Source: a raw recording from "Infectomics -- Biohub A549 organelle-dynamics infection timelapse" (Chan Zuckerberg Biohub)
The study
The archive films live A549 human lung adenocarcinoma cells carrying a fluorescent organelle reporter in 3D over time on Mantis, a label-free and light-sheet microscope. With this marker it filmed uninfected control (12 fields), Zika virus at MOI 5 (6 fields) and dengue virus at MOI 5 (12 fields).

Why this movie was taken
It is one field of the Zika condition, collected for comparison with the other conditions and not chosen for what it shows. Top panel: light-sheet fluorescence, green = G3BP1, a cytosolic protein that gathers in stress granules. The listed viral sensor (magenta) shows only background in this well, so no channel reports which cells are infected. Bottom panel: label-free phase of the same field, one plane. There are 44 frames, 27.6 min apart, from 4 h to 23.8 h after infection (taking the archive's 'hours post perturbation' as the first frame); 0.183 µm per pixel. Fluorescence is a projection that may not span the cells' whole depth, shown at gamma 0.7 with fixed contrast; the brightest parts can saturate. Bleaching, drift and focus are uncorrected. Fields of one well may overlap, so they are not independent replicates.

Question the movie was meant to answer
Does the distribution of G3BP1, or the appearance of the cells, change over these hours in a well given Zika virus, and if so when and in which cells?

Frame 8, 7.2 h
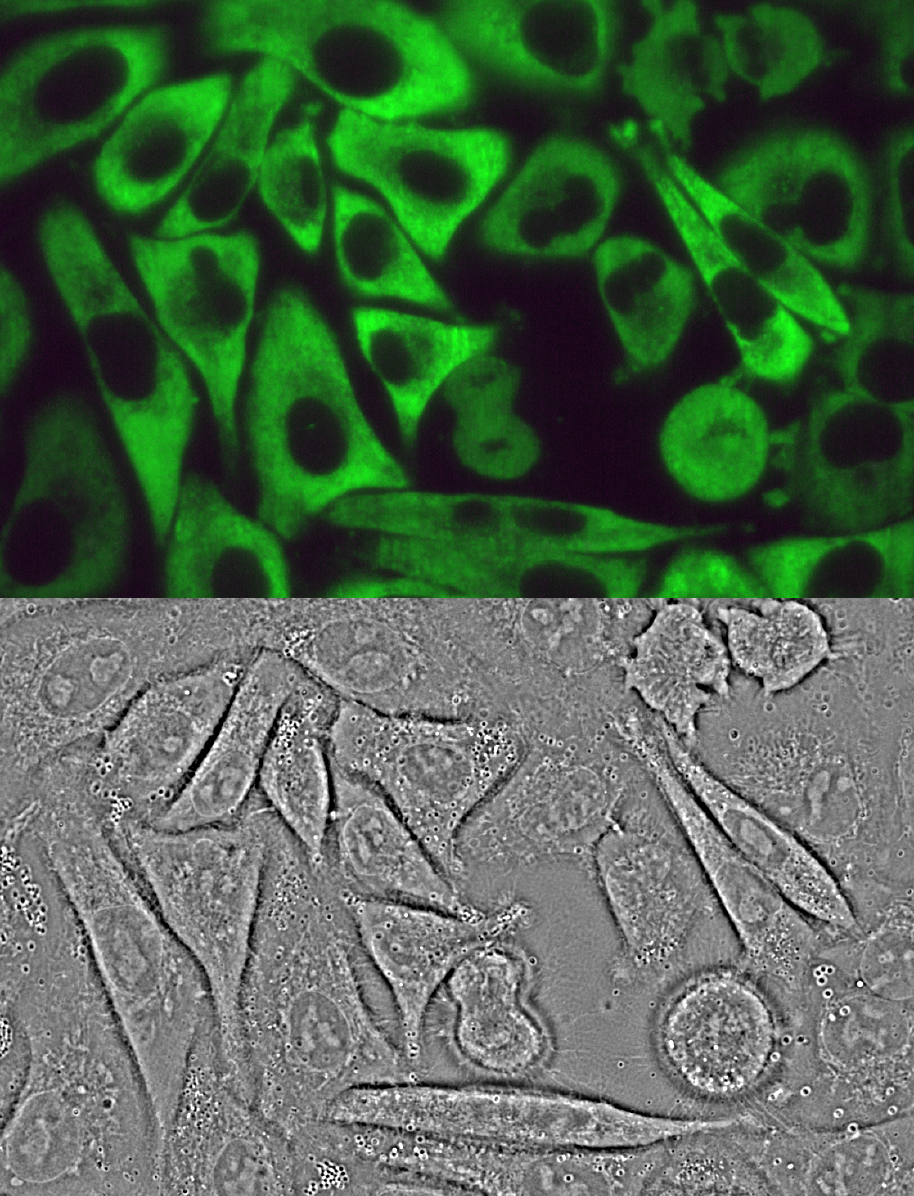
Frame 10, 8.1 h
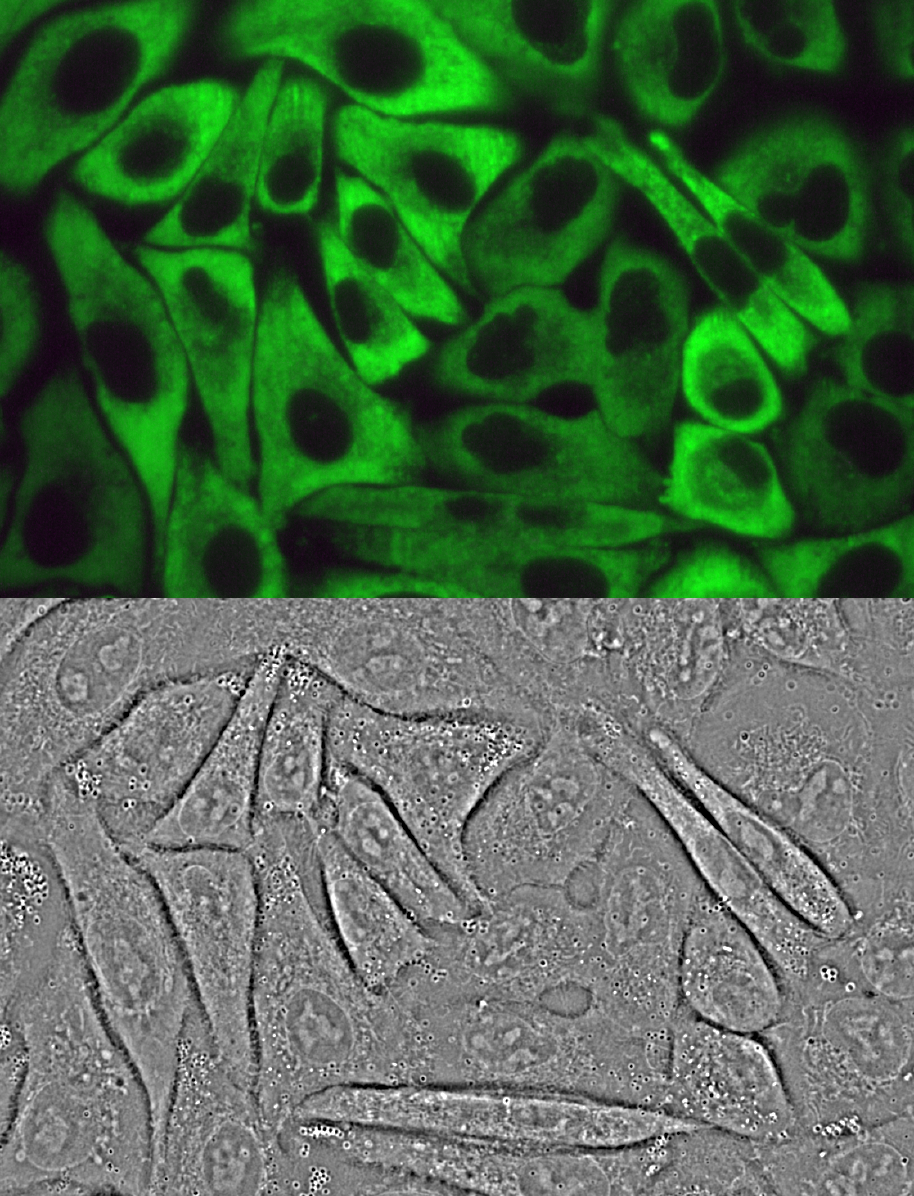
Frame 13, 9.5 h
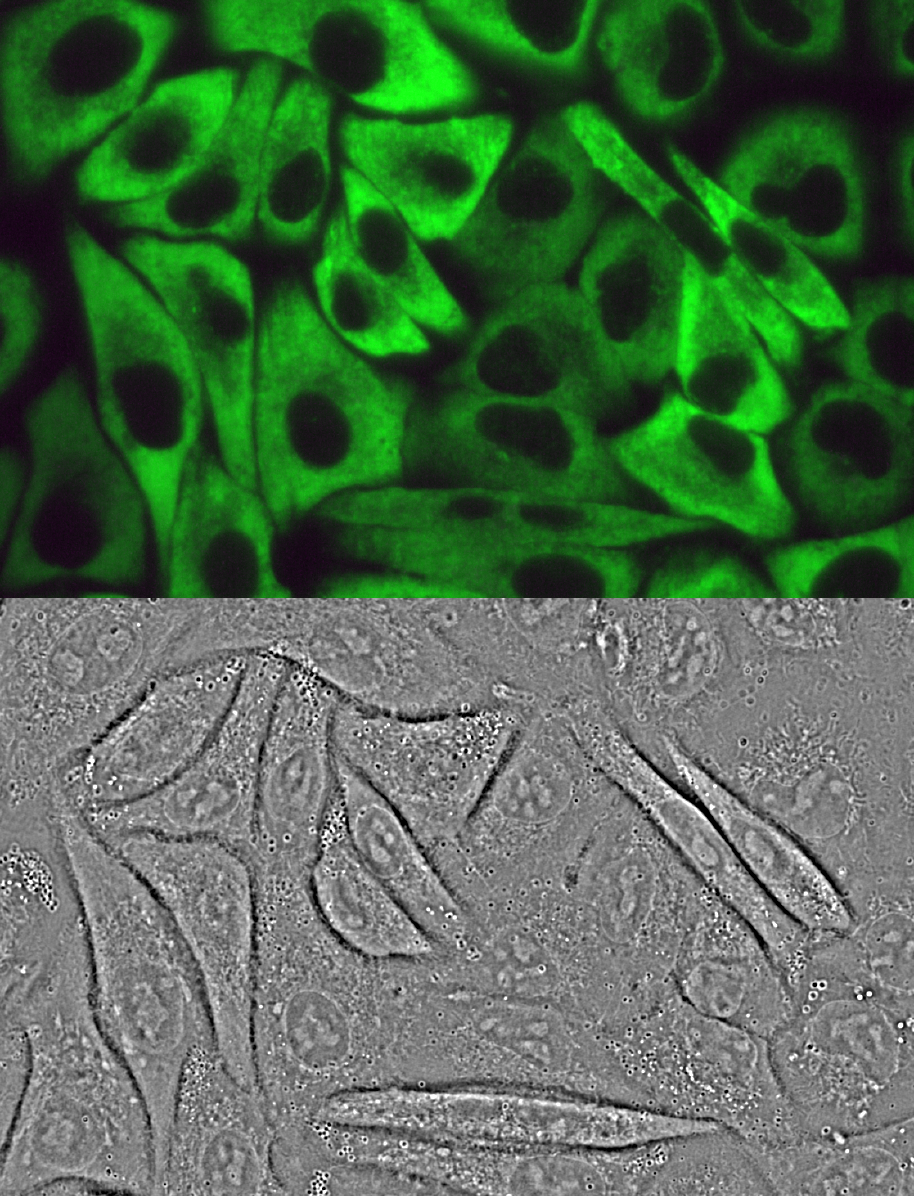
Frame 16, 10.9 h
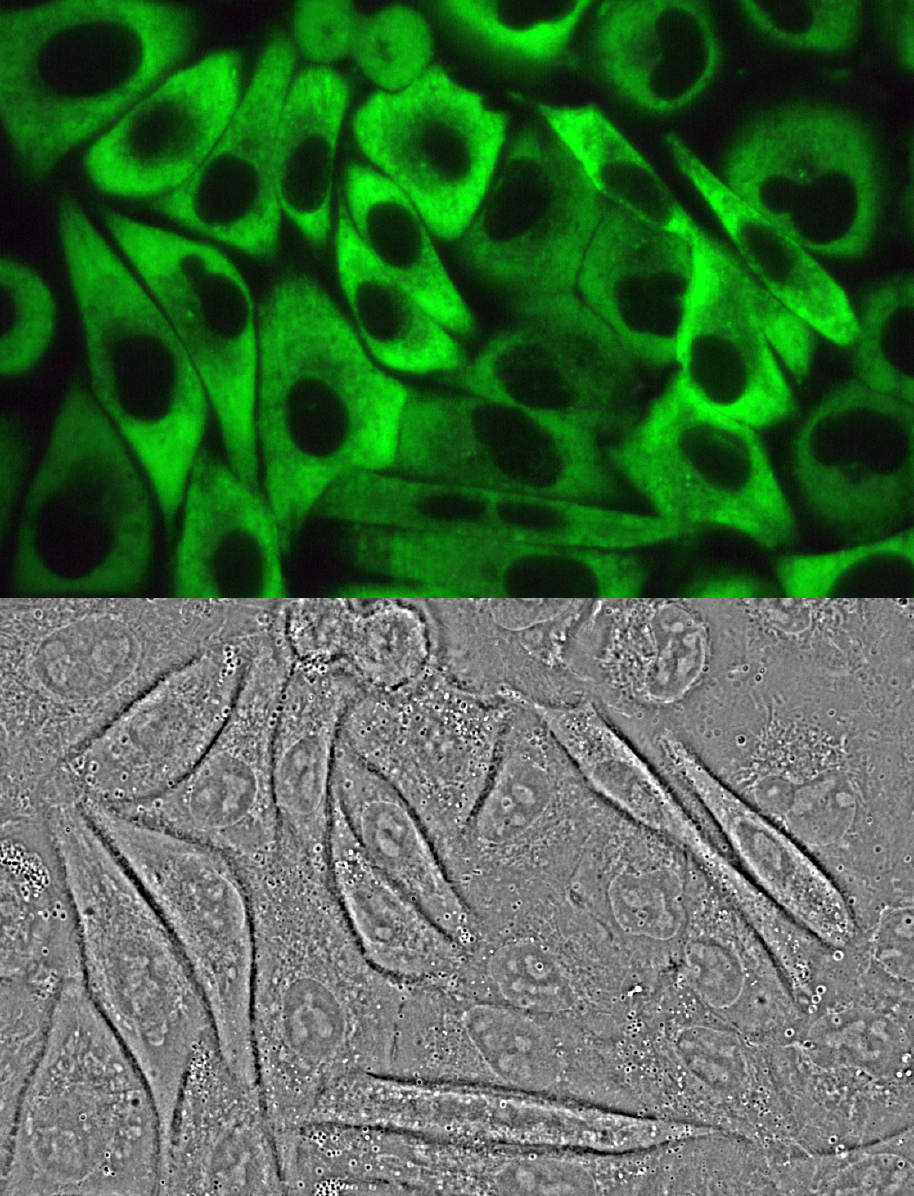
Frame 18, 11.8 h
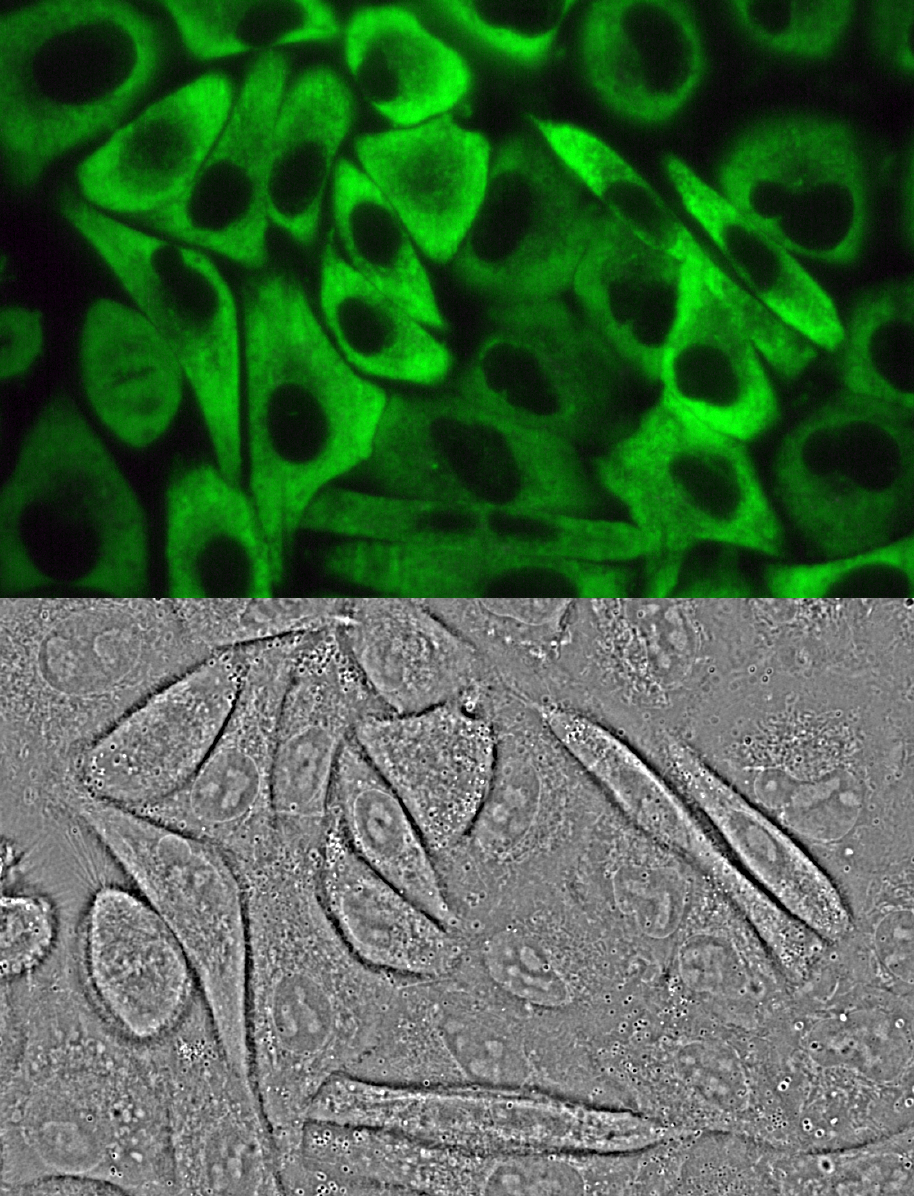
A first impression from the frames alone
Sister cells diverge: one forms stable stress granules, the other stays diffuse. Seen: the cell round at 7.2 h yields two bright daughters at 7.7 h that remain adjacent. The lower one fills with granules by 19.2 h and keeps them to 23.8 h, while the upper one stays without convincing granules. The sisters started with similar reporter level, age and location, and the mother was already in the virus-treated well. Inference: granule onset may depend on uneven inheritance of virus or host factors, on separate infection after division, or on a stochastic PKR threshold. Inherited reporter level and local medium stress become weaker explanations.

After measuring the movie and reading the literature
Sister cells can differ in virus-linked granules
In a Zika-treated well, one of two cells born from the same division filled with G3BP1 spots 11.5 hours later while its twin showed none in the remaining 4.6 hours filmed, but in three of the five sister pairs followed in which spots appeared, both twins got them, about one to three hours apart.

What cannot be tested comes first: no channel marks infection, no stain reports PKR or RNase L, and only a projection is available. The cause of any sister difference is therefore inference.

The observation is right, for one pair. One bright cell rounds at 7.2 h and splits into two touching daughters, followed to the end. The lower daughter has no distinct granules at 18.7 h, is full of them at 19.2 h and keeps them to 23.8 h. Its touching sister stays diffuse: five strong spots over five sampled frames, where the lower cell's density predicts about 58. Granules pasted into the upper cell were recovered 52-92% of the time at the looser threshold, so brightness does not hide them; granules outside the projected depth could still be missed. Sudden filling of the lower cell is hard to produce by projection, since neighbours in the same frames do not change. Two points weaken the original wording: the narrow sister is locally brighter, and its texture rises slightly in the last frames, which might be a late onset.

Do sisters diverge? Of five followed pairs in this well with any granules, two were still split when filming stopped and three had both sisters positive, about 1, 1.4 and 3.2 h apart. The count speaks against a general claim of divergence. The simplest reading is an abrupt switch with scattered timing, cut off by the end of the film. Against that, the focal lag, over 4.6 h, is longer than any completed one, so a truly uninfected or resistant sister remains possible. Nor is sister likeness established: the shuffle (P 0.014-0.058) rests on assumed negative pairs, and two of the three agreeing pairs lie in the same cluster. Granules can also fade, as in a cell of field 001000.

Late spot counts rise in the four Zika fields and not in two uninfected fields, though control counts earlier in the film overlap the lower Zika values and one rounded control cell has spots at the last frame. This is one well against one.

'Stress granule' is itself an inference. In A549 cells double-stranded RNA mainly yields small round G3BP1 bodies that need RNase L and not PKR (PMC7008361). These spots could be either, so the proposed PKR threshold is unsupported.

The nearest known result is that a minority of fixed Zika-infected cells carry granules (PMC6613768). The record has no paper. What is left as new is small: live onset times in five sister pairs. Tracking all pairs in the six fields beyond 24 h, with an infection stain and z-planes, would settle it.

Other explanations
1) Only the lower daughter is effectively infected, through later infection or uneven inheritance (30%). For: earliest division of the five pairs (frame 8-9 v 18-23), lag longer than any completed one. Against: no infection marker; not separable from timing. 2) Different PKR/RNase L or other host level in the sisters: one possible cause of either reading; untestable here. 3) Optical (about 8%): upper sister's granules outside the projected depth or masked by brightness. Against masking: pasted granules recovered. Depth is untested. 4) Tracking error (<2%); checks. 5) General stress, light or well effect (about 5%): 0 of 2 control movies show it in spread cells in sampled frames, but one rounded control cell has spots at frame 44, and one well against one cannot exclude a well effect. 6) Identity: spots may be RNase L-dependent bodies, not stress granules; wild-type A549 given dsRNA form the former. Small round spots are compatible by eye only. This changes the name, not the sister difference.

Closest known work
Nearest opened: PMC6613768 (passages read): fixed Huh7 cells, Zika MOI 5, 24 h; ~10% with TIA-1 granules, 1-25% depending on marker. Same: minority response. Differs: fixed, other cell line, no lineage. Left as new: live onset times in sister cells, five pairs. PMC7008361 (passages read): A549 and U-2 OS after poly(I:C); small spherical G3BP1 bodies needing RNase L. Same: cell line, marker, shape by eye. Differs: no virus, no sister comparison. PMC5315225 (flavivirus translation suppression): not available. PMC9925369, PMC7307175 (search abstracts only): PKR/RNase L and granules. PMC7932692 (abstract only): bacterial sisters drift apart with time. No paper found on granule onset in sisters after virus; open collection only.

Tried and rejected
Whole-field spot counts: too blunt for single cells. Last eight frames: main 131-176, 001001 167-210, 001000 80-180, 002000 184-289; controls 72-80 and 81-103. Against: controls reach 136 and 146 earlier in the film, and one late 001000 frame falls to 80, so the ranges overlap; texture, debris and focus (frames 29-32 in 001000 are dim) contribute. These ranges correct those in my first version. Threshold 0.12 rejected for counting (16-37 texture spots in the lower cell before onset). Field-overlap correlation gave a value above 1 and settled nothing; the 001001 pair is distinct from the focal pair because it divides at frames 20-21, not 8-9. Granule state can be lost: a cell in 001000 has granules at frame 40 and not at 44, and the lower daughter of the main left pair has few left by frames 38-41, so a single-time negative is weak. Upper cell saturated up to 15% at frames 18-23, but 0-1.5% from frame 28.

